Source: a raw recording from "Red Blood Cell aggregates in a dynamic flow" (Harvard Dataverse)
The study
The authors developed an automatic method to detect red blood cell aggregates in microchannel flow. Human cells in autologous plasma are sheared by a co-flowing second fluid. The collection covers two samples (#6 at 23 °C, #11 at 37 °C), three hematocrits (5, 10, 15%) and five flow rates, one recording each.

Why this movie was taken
It is the 10% hematocrit, 5 µL/hr condition (lowest flow rate), sample #6, 23 °C. The flow rate comes from the file name; the shear rate is unknown. Transmitted light, 20X, cropped to the blood layer; entraining fluid above, wall below, flow right to left (all inferred). Only the processed video exists: tint is not a stain or an identity but detected size in each frame, blue small, green medium, red large (order inferred, limits unknown). Black circles appear to mark centroids. Touching or overlapping cells can be tinted as one object, so a colour change need not mean binding or break-up. Motionless specks are probably dirt. 60 frames, 0.125 s apart (subsampled from 160 frames/s), 0 to 7.4 s; about 0.54 µm/pixel (inferred). Time since flow onset is unknown; no stimulus is recorded.

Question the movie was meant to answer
What sizes of cell groups are detected in the sheared layer under this condition, and how do they move and change over time?

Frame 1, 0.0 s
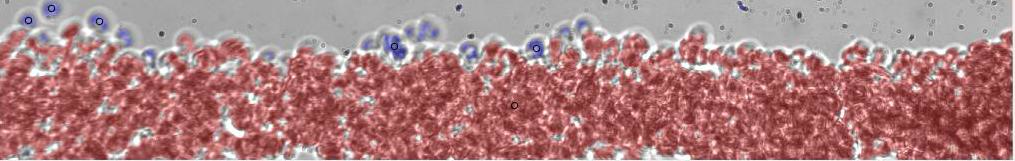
Human red cells suspended in their own plasma form a layer that a second fluid drags along a microchannel. Red cells are soft discs, and in plasma they stick together weakly and reversibly. Other work attributes this to fibrinogen and other large proteins, which either bridge neighbouring membranes or, being depleted between them, let osmotic pressure push the cells together. Shear pulls such contacts apart, while slow flow gives cells time to meet and adhere. This recording tests that balance at the lowest flow rate, where large aggregates should be favoured.

At this moment the cells are crowded into an almost continuous network: the size detector classes nearly the whole layer as large, with one centroid marked deep inside it, and only small cell-free plasma gaps interrupt it. Along the border with the entraining fluid, the network gives way to bulging single cells and a few separate cells or small clusters, classed as small. The layer looks denser than 10% hematocrit suggests, probably because cells overlap through the channel depth, and perhaps because they have settled. The large class therefore cannot prove that all these cells adhere. One still frame also cannot show motion or shear; later frames must reveal whether neighbours travel together or separate.

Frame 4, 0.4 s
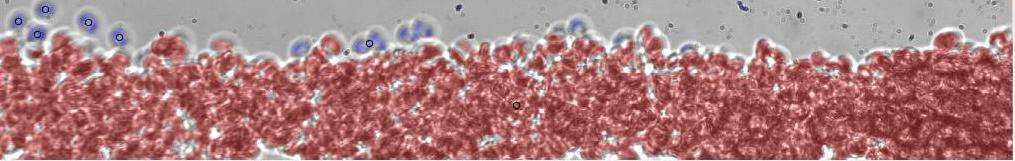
The red-cell layer is being carried along the channel and is speeding up: cells beside the wall go from about 28 to 34 µm/s within this interval, so shear on cell contacts is rising. The upper edge still holds together. Two bulging cell groups on it travel downstream about 30 µm, roughly 75 to 90 µm/s, keeping their compact outlines. That fits adhesion, though cells pushed along together by their neighbours would look the same.

The separate small-class cells lying out in the clear fluid at the downstream end do not race ahead: they and one small cluster drift only about 10 to 15 µm/s. Their broad halos suggest that they lie out of focus, probably near the channel floor or roof where flow is slow. Some cells I took for the layer's loose fringe may therefore sit at another depth, rather than being shed by shear.

Two edge groups turn medium at 0.1 s; the one that can be followed clearly is large again by 0.3 s without visible cell separation, so this is detector linking, not break-up. Inside the layer, packing is too dense to follow individual cells, and the stationary central centroid says nothing about their speed.

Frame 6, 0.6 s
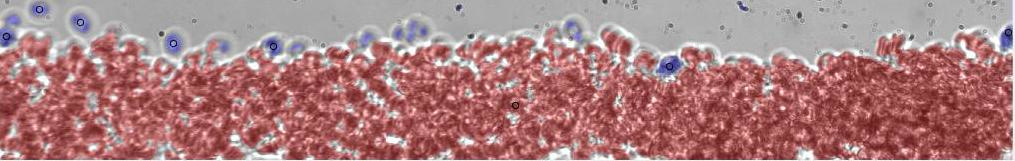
The layer flows still faster, and its cells now show signs of shearing past one another. Two groups on its upper edge advance about 30 µm (roughly 120 µm/s), while another prominent edge group and a recognisable plasma gap near the wall move at only about 70 µm/s. Part of the rise is the whole flow speeding up, since cells right beside the wall now drift at about 37 µm/s. If those gaps trace nearby cells, shear across the layer is probably around 1 per second, gentle enough for plasma-driven aggregates to survive in other studies (PMC6053157).

Two protruding edge groups show parallel bands, resembling rouleaux: discs stacked face to face and seen side-on. They keep this form for at least one frame interval while moving, which favours adhesion over chance contact, though overlap remains possible.

The out-of-focus cells still creep at about 15 µm/s. One becomes separately detected when a faster edge group slides past it, while another merges into the large class. The layer's passage beneath or above them explains both changes without detachment or binding.

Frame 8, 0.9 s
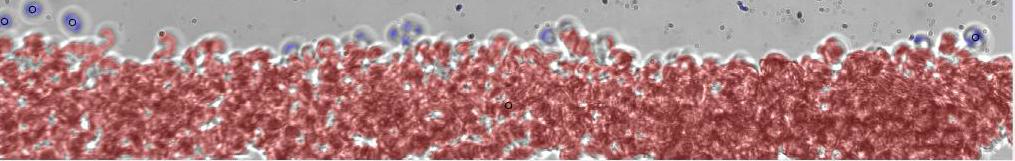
The layer keeps flowing with cells still crowded, and one rouleau-like edge group survives further transport. It moves about 32 µm downstream at roughly 125 µm/s and still shows bands halfway, then becomes a rounder, less clearly striped mass. It may have turned or changed depth; no departing cells are visible. Its class goes from large to small and back while it keeps its place on the edge, so "small" here includes a banded group that is probably several cells, and the change need not mean break-up.

Near the wall, a plasma gap travels at about 60 µm/s, supporting the modest shear inferred earlier. The haloed cells beyond the layer's edge at the downstream end, and a loose cluster farther back, still creep at 13 to 17 µm/s, but another haloed edge cell moves near 70 µm/s. Cells outside focus therefore probably occupy several depths with different flow speeds. A second rouleau-like group reaches one slow cell and the detector joins them, as expected if they merely overlap; binding cannot be shown.

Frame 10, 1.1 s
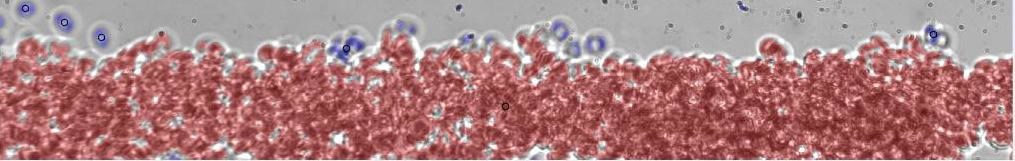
The cell layer keeps sliding past slower cells at other depths, and again this, rather than shedding, explains most newly separate objects. At the upstream part of the fast edge, a prominent compact cell group travels about 32 µm at 127 µm/s with little change in outline, as adhering cells would, though simple crowding is not excluded. The haloed cell behind it moves at about 90 µm/s, between the fast edge and the 14 to 20 µm/s creepers, supporting a range of depths.

Mid-layer, a fast edge group slides out from around two creeping haloed cells, which switch from large or undetected to small while barely moving. Farther downstream another creeping cell does the same. A separately detected small-class cluster also appears on the edge; it probably combines a slow cell with passing layer cells.

Near the wall, a plasma gap drifts at about 55 to 60 µm/s and becomes more compact, so neighbouring cells are probably rearranging slightly under shear. No clear binding or break-up is visible.

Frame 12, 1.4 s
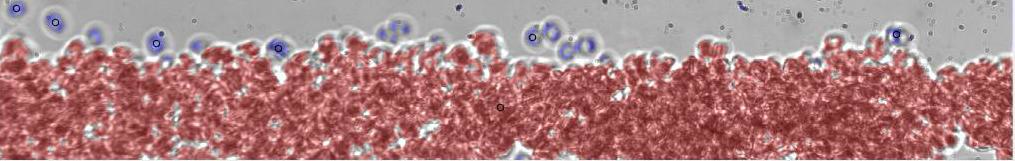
The layer is still being sheared as a cohesive, deformable mass, and a prominent edge group now looks more like a true aggregate. This compact group, followed in the last note, travels another 31 µm at about 125 µm/s. It opens into two lobes that stay together, one of them ending up banded like a short rouleau. The cells have probably turned together, exposing a stack side-on; no cell is seen leaving.

Plasma gaps sharpen the velocity profile: those at the wall move at about 40 to 50 µm/s and those a little higher at about 70, so shear is probably near 1 to 2 per second. One of the higher gaps flattens along the flow as cells around it shift.

Haloed cells at other depths still creep at 12 to 20 µm/s. One beside the mid-layer cluster becomes visible as a fast edge group slides off it, while another near the downstream end joins the large class and then separates again, so neither shows shedding or binding.

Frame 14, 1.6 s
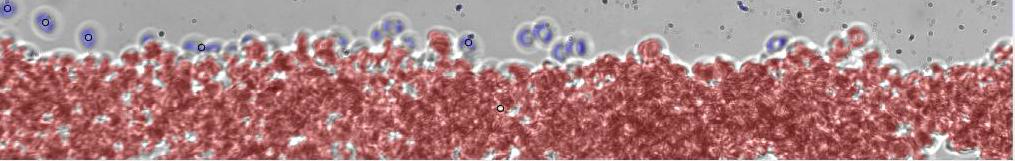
The layer's prominent edge group keeps behaving like a flexible aggregate. It travels another 33 µm at about 130 µm/s while its two lobes close back into one rounded mass, with no visible cell loss. Its cells have probably turned or folded together under shear, although overlap at different depths could also produce this change.

Farther upstream, two neighbouring edge cells or groups move together at about 80 µm/s, staying some 10 µm apart. The trailing one changes from small to large without drawing closer, so the detector has joined objects already travelling together. Ahead of them, another edge object moves at roughly 120 µm/s and pulls away, its separation growing from about 23 to 32 µm; it turns small as the detector splits it from the layer. Different depths probably explain these unequal edge speeds.

A large plasma gap at the wall drifts at only about 40 to 47 µm/s, a little faster than wall cells moved earlier, so the driving flow is still creeping upward while the shear inferred earlier persists. Haloed cells still creep at 14 to 19 µm/s.

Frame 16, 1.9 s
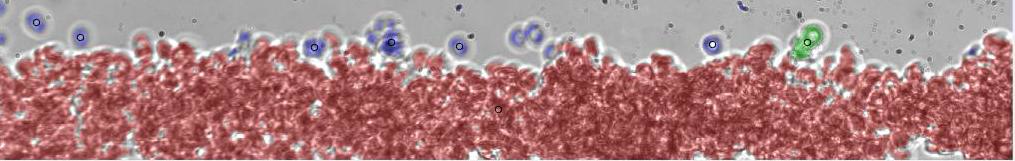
The sheared layer is now carrying a loosely attached edge cell away from slower neighbours. The leading object from the last note moves about 35 µm at 140 µm/s, while the two-lobed group behind it makes only about 100 µm/s; their separation grows from 32 to 47 µm. The leader changes from a tilted oval to a round disc, so it is probably a single cell tumbling. The trailing lobes stay joined while the detector drops them from large to medium. They were cut from the layer's outline, so no break-up is needed.

The long-followed aggregate also reaches roughly 140 µm/s. It seems two-lobed again, but one lobe may be a creeping cell it has just covered. Just beneath, small plasma gaps travel at about 80 µm/s and merge into an oblique cleft, while the wall gap moves at about 45. Shear is therefore probably steeper near the edge, perhaps 3 per second, if these features share a depth.

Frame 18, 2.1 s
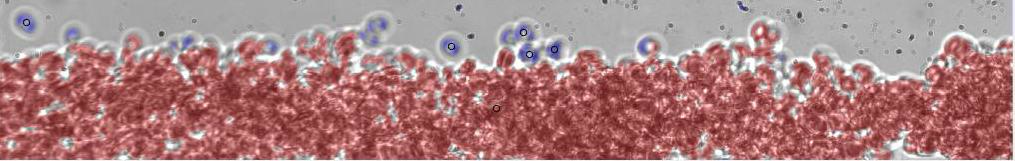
The loose edge cell keeps outrunning the two-lobed group behind it, so weakly held parts of the layer are still being drawn apart by unequal flow. The leader travels another 35 µm at about 140 µm/s, while the group's upper lobe covers only about 26 µm at 105 µm/s, widening their separation to roughly 60 µm. The group stays connected; its change from medium to large is the detector rejoining it to the layer. The leader, still apparently one disc, ends up tinted part small, part large, so class does not count cells.

The long-followed aggregate is harder to judge. A compact oval advances at about 130 µm/s, leaving two haloed, small-class objects behind. They are probably creeping cells it had covered, but one could be its trailing lobe, so its survival intact is no longer certain. A second edge group slides clear of a creeping cluster at about 95 µm/s, a plainer case of uncovering. Wall gaps still drift at about 50 µm/s, so shear persists.

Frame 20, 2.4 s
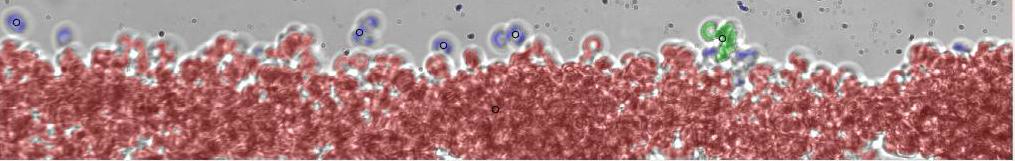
The sheared edge keeps stretching weakly held cell groups. In the two-lobed group, the leading lobe travels about 28 µm (110 µm/s) and the trailing one only about 23 µm. Their centres open from about 6 to 11 µm apart, and the leading lobe now looks like a disc seen face-on. The pair is probably turning or being pulled open, but it still touches, so break-up is not shown. Its medium class reflects the detector cutting it from the layer. The loose cell ahead has slowed to about 115 µm/s and gains almost no further distance. Cells beside the wall slow slightly too, from about 45 to 41 µm/s, so the driving flow may have begun to weaken, though the loose cell may also sit deeper in the flow profile.

In the long-followed aggregate, at least one object I took for an uncovered creeper travels at about 120 µm/s, so it belongs to the moving edge. The oval ahead makes about 140 µm/s and rounds up like a tumbling cell, widening their gap from about 13 to 17 µm. This may be an aggregate separating, or only overlapping cells diverging.

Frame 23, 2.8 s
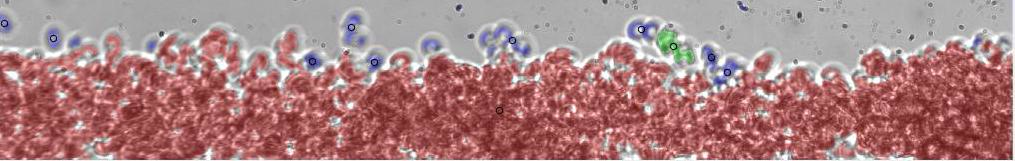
The shear is now drawing the two-lobed edge group into an oblique chain, as expected of flexible, weakly adhering cells whose outer end sits in faster plasma. Its leading, face-on cell travels about 39 µm at 105 µm/s, while its lower trailing end makes only about 50 to 55. The group's length grows from roughly 20 to 35 µm. If the chain lies at one depth, that difference implies local shear of about 4 per second. The detector finally splits off a small-class leading pair from the medium-class remainder, but no wide plasma gap separates them. This may be the start of break-up, or faster cells sliding off slower ones at another depth.

The driving flow is weakening meanwhile: cells beside the wall slow from about 40 to 33 µm/s, and those a little higher from about 50 to 43. The loose cell ahead, which turns from a ring to a tilted oval, probably by tumbling, accordingly no longer outruns the group and stays about 63 µm ahead. It then reaches a creeping cluster, an encounter that need not mean binding. Haloed cells creep at 12 to 17.

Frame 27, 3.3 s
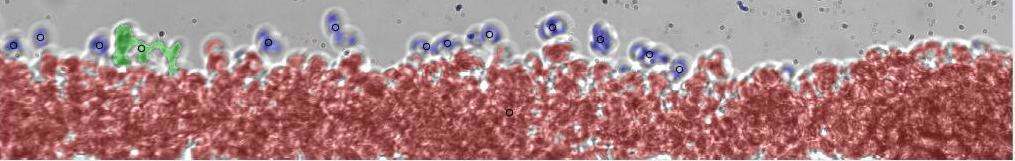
The shear now appears to pull the oblique edge chain apart, giving this movie's clearest evidence so far of break-up. Its outermost part, one or two face-on cells, moves at about 95 to 100 µm/s, while the next cell makes about 70 and the lower remainder about 50. The first two move from about 17 to 26 µm apart, and a clear fluid gap opens by 3.1 s. Speed falls stepwise toward the layer, implying local shear of about 3 to 4 per second. Weak contacts have probably yielded to that gradient, but cells at different depths that only overlapped would separate the same way. The driving flow keeps weakening as the chain opens, with wall cells slowing from about 33 to 26 µm/s, so no surge of flow triggers the separation.

The loose cell ahead seems to pass the creeping cluster and emerge downstream, so no lasting capture is evident. Far downstream, the detector groups a tall edge cluster moving at about 100 µm/s with material travelling nearer 60; this medium object is therefore probably not one aggregate. Mid-layer, a small plasma gap drifts at about 50 µm/s.

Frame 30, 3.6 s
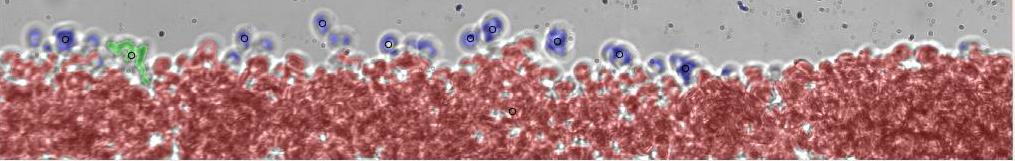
The opened edge chain keeps drawing apart, so its former members now travel as a file of separate objects. The outermost disc covers about 32 µm (85 µm/s), the next about 23 µm (60 µm/s) and the third only about 16 µm. The spacings each widen from roughly 26 to 33–35 µm. Any contacts among them have not re-formed, though different depths could still explain the spread. The outer disc reaches a creeping cell, but contact alone does not show adhesion.

Downstream, the mixed medium object also comes apart: its tall front runs at 85 µm/s while the trailing material makes about 45, widening their separation from about 25 to 42 µm. The front turns large, then small, while the medium class passes to the trailing material. This supports two unequally carried groups rather than one aggregate.

The driving flow continues to slacken through the whole layer: cells beside the wall now drift at about 22 µm/s, roughly half their speed at 2 s, and the followed edge objects slow with them. The speed differences, and thus shear, persist at the edge.

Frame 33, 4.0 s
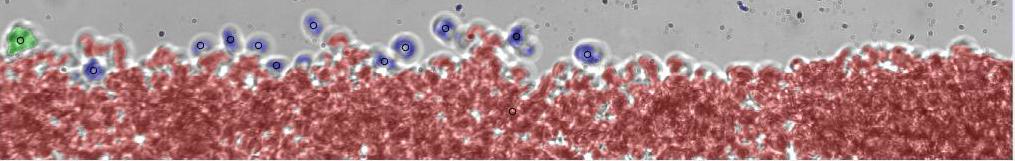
The entraining flow is still weakening across the whole layer, though the fall is now flattening out: cells beside the wall slow only from about 22 to 19 µm/s, so shear on cell contacts approaches a low. The former chain members still separate, but more slowly: the outer disc covers about 25 µm (67 µm/s), the next about 58 µm/s and the third about 45, while their spacings open only from 33–35 to roughly 38 µm. Local shear is probably nearer 1.5 to 2 per second, milder conditions under which contacts should last longer. A haloed creeper that can be followed well slows too, from about 18 to 12 µm/s, so it is probably carried by slow fluid at another depth rather than fixed to the surface.

The outer disc meets a creeping cell, is classed medium for one frame, then moves past as small, so no lasting capture occurs. The downstream front likewise turns medium as it overlaps a creeper. The material behind it rejoins the large class, again without demonstrable binding.

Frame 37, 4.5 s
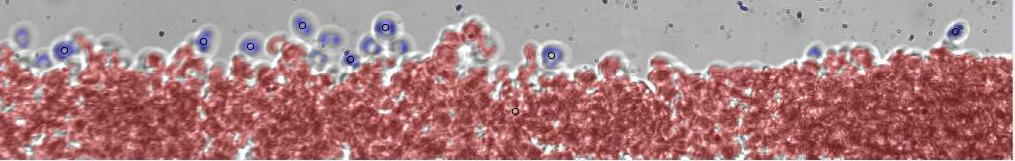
The slackening has stopped: the layer now moves at a low, steady speed, about 19 µm/s beside the wall and 30 in its middle, so cells are sheared gently and fast and slow cells have longer to stay in contact. Plasma gaps along the wall drift at about 12 to 25 µm/s, and two haloed creepers at about 8 to 12.

The former chain still spreads: the outer disc moves at about 64 µm/s, the middle object at 45 and the third at 38, opening their spacings to about 47 and 41 µm. Shear near the edge is probably still around 2 per second, steeper than within the layer.

The middle object gains on a slower edge group (about 27 µm/s), joins the large class, and together they arch over a plasma cleft. This may be renewed adhesion, though overlap would look the same. The third object is large only briefly, then small again.

Upstream, a newly arrived cell, probably tumbling, outruns the edge at about 80 µm/s.

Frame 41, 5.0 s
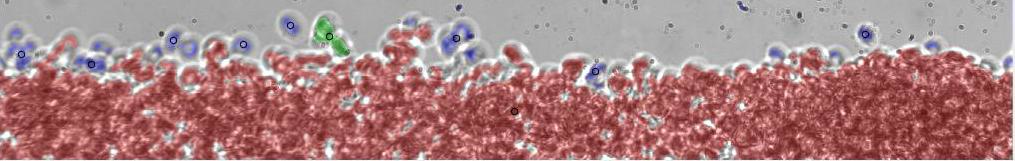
The flow picks up slightly, and the persisting shear now splits the arched edge group. Cells beside the wall speed up from about 19 to 22 µm/s and those in mid-layer from about 31 to 34. The middle member of the former chain moves at about 57 µm/s and flattens against the layer's edge, while the arch's trailing limb makes only about 32. The limb is first classed small, and fluid then opens between them, so the renewed adhesion I suggested was either too weak to last or only overlap.

The outer disc still travels at about 65 µm/s. It turns large, then medium, as it passes over slower edge cells and covers a two-lobed creeper; its trailing lobe lags, so this medium object is probably not one aggregate.

Wall gaps drift at about 10 to 27 µm/s, while a gap just below the edge makes about 53 and lengthens briefly along the flow. Averaged along the layer, shear inside it is probably only about 0.5 per second. The upstream tumbling cell speeds up to about 95 µm/s and halves its distance to a slower edge group (45 µm/s), as expected in the recovering flow.

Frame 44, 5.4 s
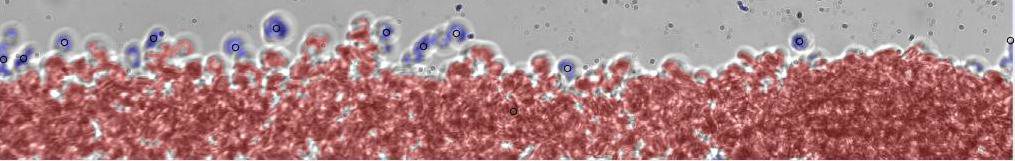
Shear keeps turning apparent clusters over rather than building lasting ones. The outer disc of the former chain moves on at about 70 µm/s and overlaps a creeper ahead. Its trailing lobe makes only about 30, so their separation grows from roughly 8 to 22 µm and the medium object becomes small pieces. This supports the earlier view that it was not one aggregate.

Upstream, the tumbling cell travels steadily at about 95 µm/s. It passes directly over an edge cell moving near 30 and emerges downstream, so any contact was too brief or weak to hold it. The slight recovery of the flow crests here: wall cells reach about 23 µm/s and mid-layer cells about 37, still only half of their speed at 2 s.

Mid-layer, a cluster is medium for one frame, then two small objects: its leading part moves at about 33 µm/s while a creeper lags near 11. Nearby, two edge cells travel together at about 40–45 µm/s while their classes switch, so detection changes without clear separation.

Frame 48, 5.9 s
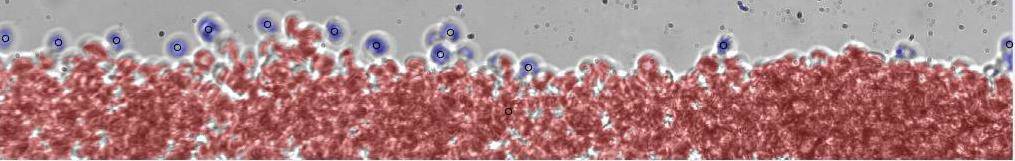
Shear keeps turning and spreading edge cells while the dense layer below changes little. A banded, upright edge group, probably a short rouleau, travels about 32 µm (65 µm/s) and leans into an oblique two-lobed mass, as expected when its outer end sits in faster plasma. Its lobes stay joined, which fits flexible adhesion, though overlap remains possible; its brief switch to small and back does not indicate break-up. Two objects behind it make about 55 and 50 µm/s, so the spacings along this file widen by a few micrometres.

The former chain's outer disc advances at about 70 µm/s and uncovers a creeper moving near 12, again passing without capture. Another edge cell slides under the paired creepers at about 45 µm/s and turns from large to small, more probably outlined separately than shed.

The brief recovery of the flow is over: mid-layer cells slow from about 37 to 29 µm/s and wall cells from 23 to 19. The upstream tumbling cell slows with them, from about 95 to 80 µm/s, as it nears the layer's edge.

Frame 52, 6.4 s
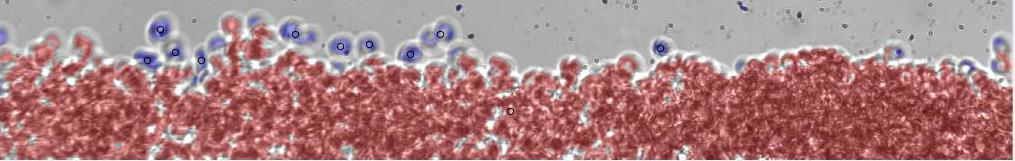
The slackened flow still stretches edge groups, while the denser layer below deforms only gently. In the oblique two-lobed group, probably a short rouleau, the outer lobe travels at about 68 µm/s and the lower one near 54, so their spacing grows from roughly 7 to 14 µm. Its brief medium class comes as the outer lobe crosses a creeping cell, which reappears behind it as small. The stretch may be stacked cells sliding apart, but release is not shown.

Just upstream, an edge cell moving at about 38 µm/s uncovers a nearly stationary one. In the haloed pair, the lower cell makes about 32 µm/s against 11, so at least one was not a true creeper and lasting adhesion between them looks unlikely.

The upstream tumbling cell slows further, to about 67 µm/s, turning large only while touching the layer. A wall gap curls around a cell and drifts near 23 µm/s, while a shallower cleft makes about 40 and opens toward the edge. Shear inside the layer is probably below 1 per second, so cells there mostly rearrange together.

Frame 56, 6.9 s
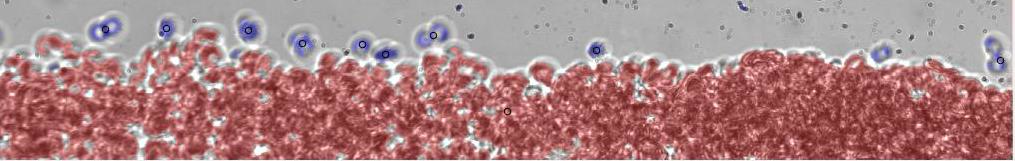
The edge cells keep exchanging neighbours rather than forming lasting clusters, as expected when contacts are weak or merely overlaps in depth. Two cells moving near 40 µm/s make this clear: one leaves a creeper (about 10 µm/s), then the next slides over the same creeper, while the first covers another farther downstream. Near the downstream end, a moving group covers a creeper, is medium for one frame and then joins the large class, so that medium object is no evidence of binding.

A tall edge group loses its outermost cell to faster plasma: this cell runs at about 68 µm/s, the rest near 54, and it turns from large to small. Ahead of it, an outer object opens into two touching lobes while travelling at about 58 µm/s, probably two adhering cells turning, though overlap is possible.

The upstream tumbling cell holds about 68 µm/s, but the layer beneath begins to slow again, wall cells falling from about 18 to 14 µm/s, so the weak shear inside it eases further.

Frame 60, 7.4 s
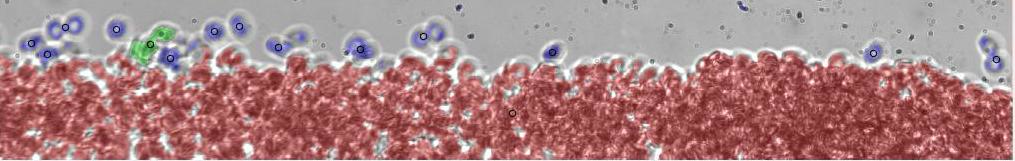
The flow keeps slackening, so the layer creeps more gently and cells keep longer contact. The touching pair at the outer edge slows from about 46 to 32 µm/s and opens slightly without parting, as two weakly adhering cells might. The upstream tumbling cell falls from about 55 to 37 µm/s, so it now slows with the layer. Wall gaps drift at only about 7–17 µm/s, and two gaps mid-layer move at nearly the same 20–24 µm/s while a branched cleft narrows to a slit: those cells mostly travel together.

Edge cells at about 25–30 µm/s uncover two creepers, and another covers a third without leaving the small class. The tall edge group turns medium only in the last frame, as fluid outlines it beneath; it may be an aggregate starting to detach, but one frame cannot show that.

Across the movie, joined edge groups suggest weak, flexible adhesion, while most class changes reflect overlap or outlining.

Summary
Human red cells in plasma flowed as a crowded layer dragged by a second fluid. Cells in plasma can stick weakly and reversibly, while shear tends to separate them. The drive was not steady. Cells beside the wall sped up from about 28 µm/s at the start to 47 at 2 s, then slowed from about 2.3 s to 19 by 4 s. They recovered slightly to 23 at 5.3 s and fell again to 11 by 7.4 s. Edge cells rose and fell with them, from about 70–140 µm/s early to mostly 25–40 at the end, so shear inside the layer probably dropped from about 1–2 to 0.3 per second. Banded, rouleau-like groups at the edge turned and folded while staying joined for part of this time. At 2.4–3.6 s one group stretched into an oblique chain and opened into separate objects while the flow was already weakening, the clearest candidate for break-up. Haloed cells, probably at other depths, crept at roughly 8–23 µm/s throughout.

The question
The movie answers this partly. Nearly the whole layer was one large-class object throughout (0.0–7.4 s), about 30,000 µm², so sizes of aggregates inside it remain unknown. In a recording of the same sample and hematocrit at 35 µL/hr, a sparser layer separates into many small, medium and large groups; here crowding, not proven adhesion, joins the cells. Marked small objects covered about 50–200 µm² and included single cells, creepers and some banded groups. Medium objects, mostly about 200–370 µm², appeared in 21 of 60 frames, at most two at once, and lasted half a second or less. Their changes mostly came from passing overlap or altered outlines; the medium object at 5.0 s came apart by 5.4 s. Marked small objects rose from about 4 per frame in the first 2.5 s to about 10 in the last second, but all small-tinted patches rose only from about 11 to 14, so more patches were outlined large enough to be marked. The 2.8–3.6 s sequence best supports shear break-up, but depth overlap is not excluded. No lasting new binding was demonstrated.

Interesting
1. The edge chain opened at an estimated local shear of only 3–4 per second, whereas banded, rouleau-like groups are visible in the same sample at a listed 27.6 per second. Either the chain was partly overlap, or adhesion is weaker at the border. Buffer diluting plasma proteins there is possible, since closely related experiments from the same group used saline as the entraining fluid, but they reported minimal mixing (PMC6053157). Confidence is low. Test: compare plasma and buffer as entraining fluid, with fluorescent fibrinogen and confocal imaging.

2. Creeping cells sped up from about 16 to 23 µm/s over the first 2 s and slowed to about 12 by 4 s, following the layer, so those followed were probably not firmly stuck. They may have settled into slow flow near the channel floor. Confidence is moderate for different depths, low for settling. Test: refocus through the depth, or match plasma density to the cells.

3. The flow changed more than fourfold near the wall during one nominal flow rate, so this recording does not sample one shear rate. Stepwise pump motion is a known problem at low rates (PMC7231304), but a passing crowd or partial blockage could do the same; a 5% hematocrit recording at the same pump setting only drifted gently upward. Confidence is high for the change, low for its cause. Test: record inlet pressure with the original recording, in repeated runs.

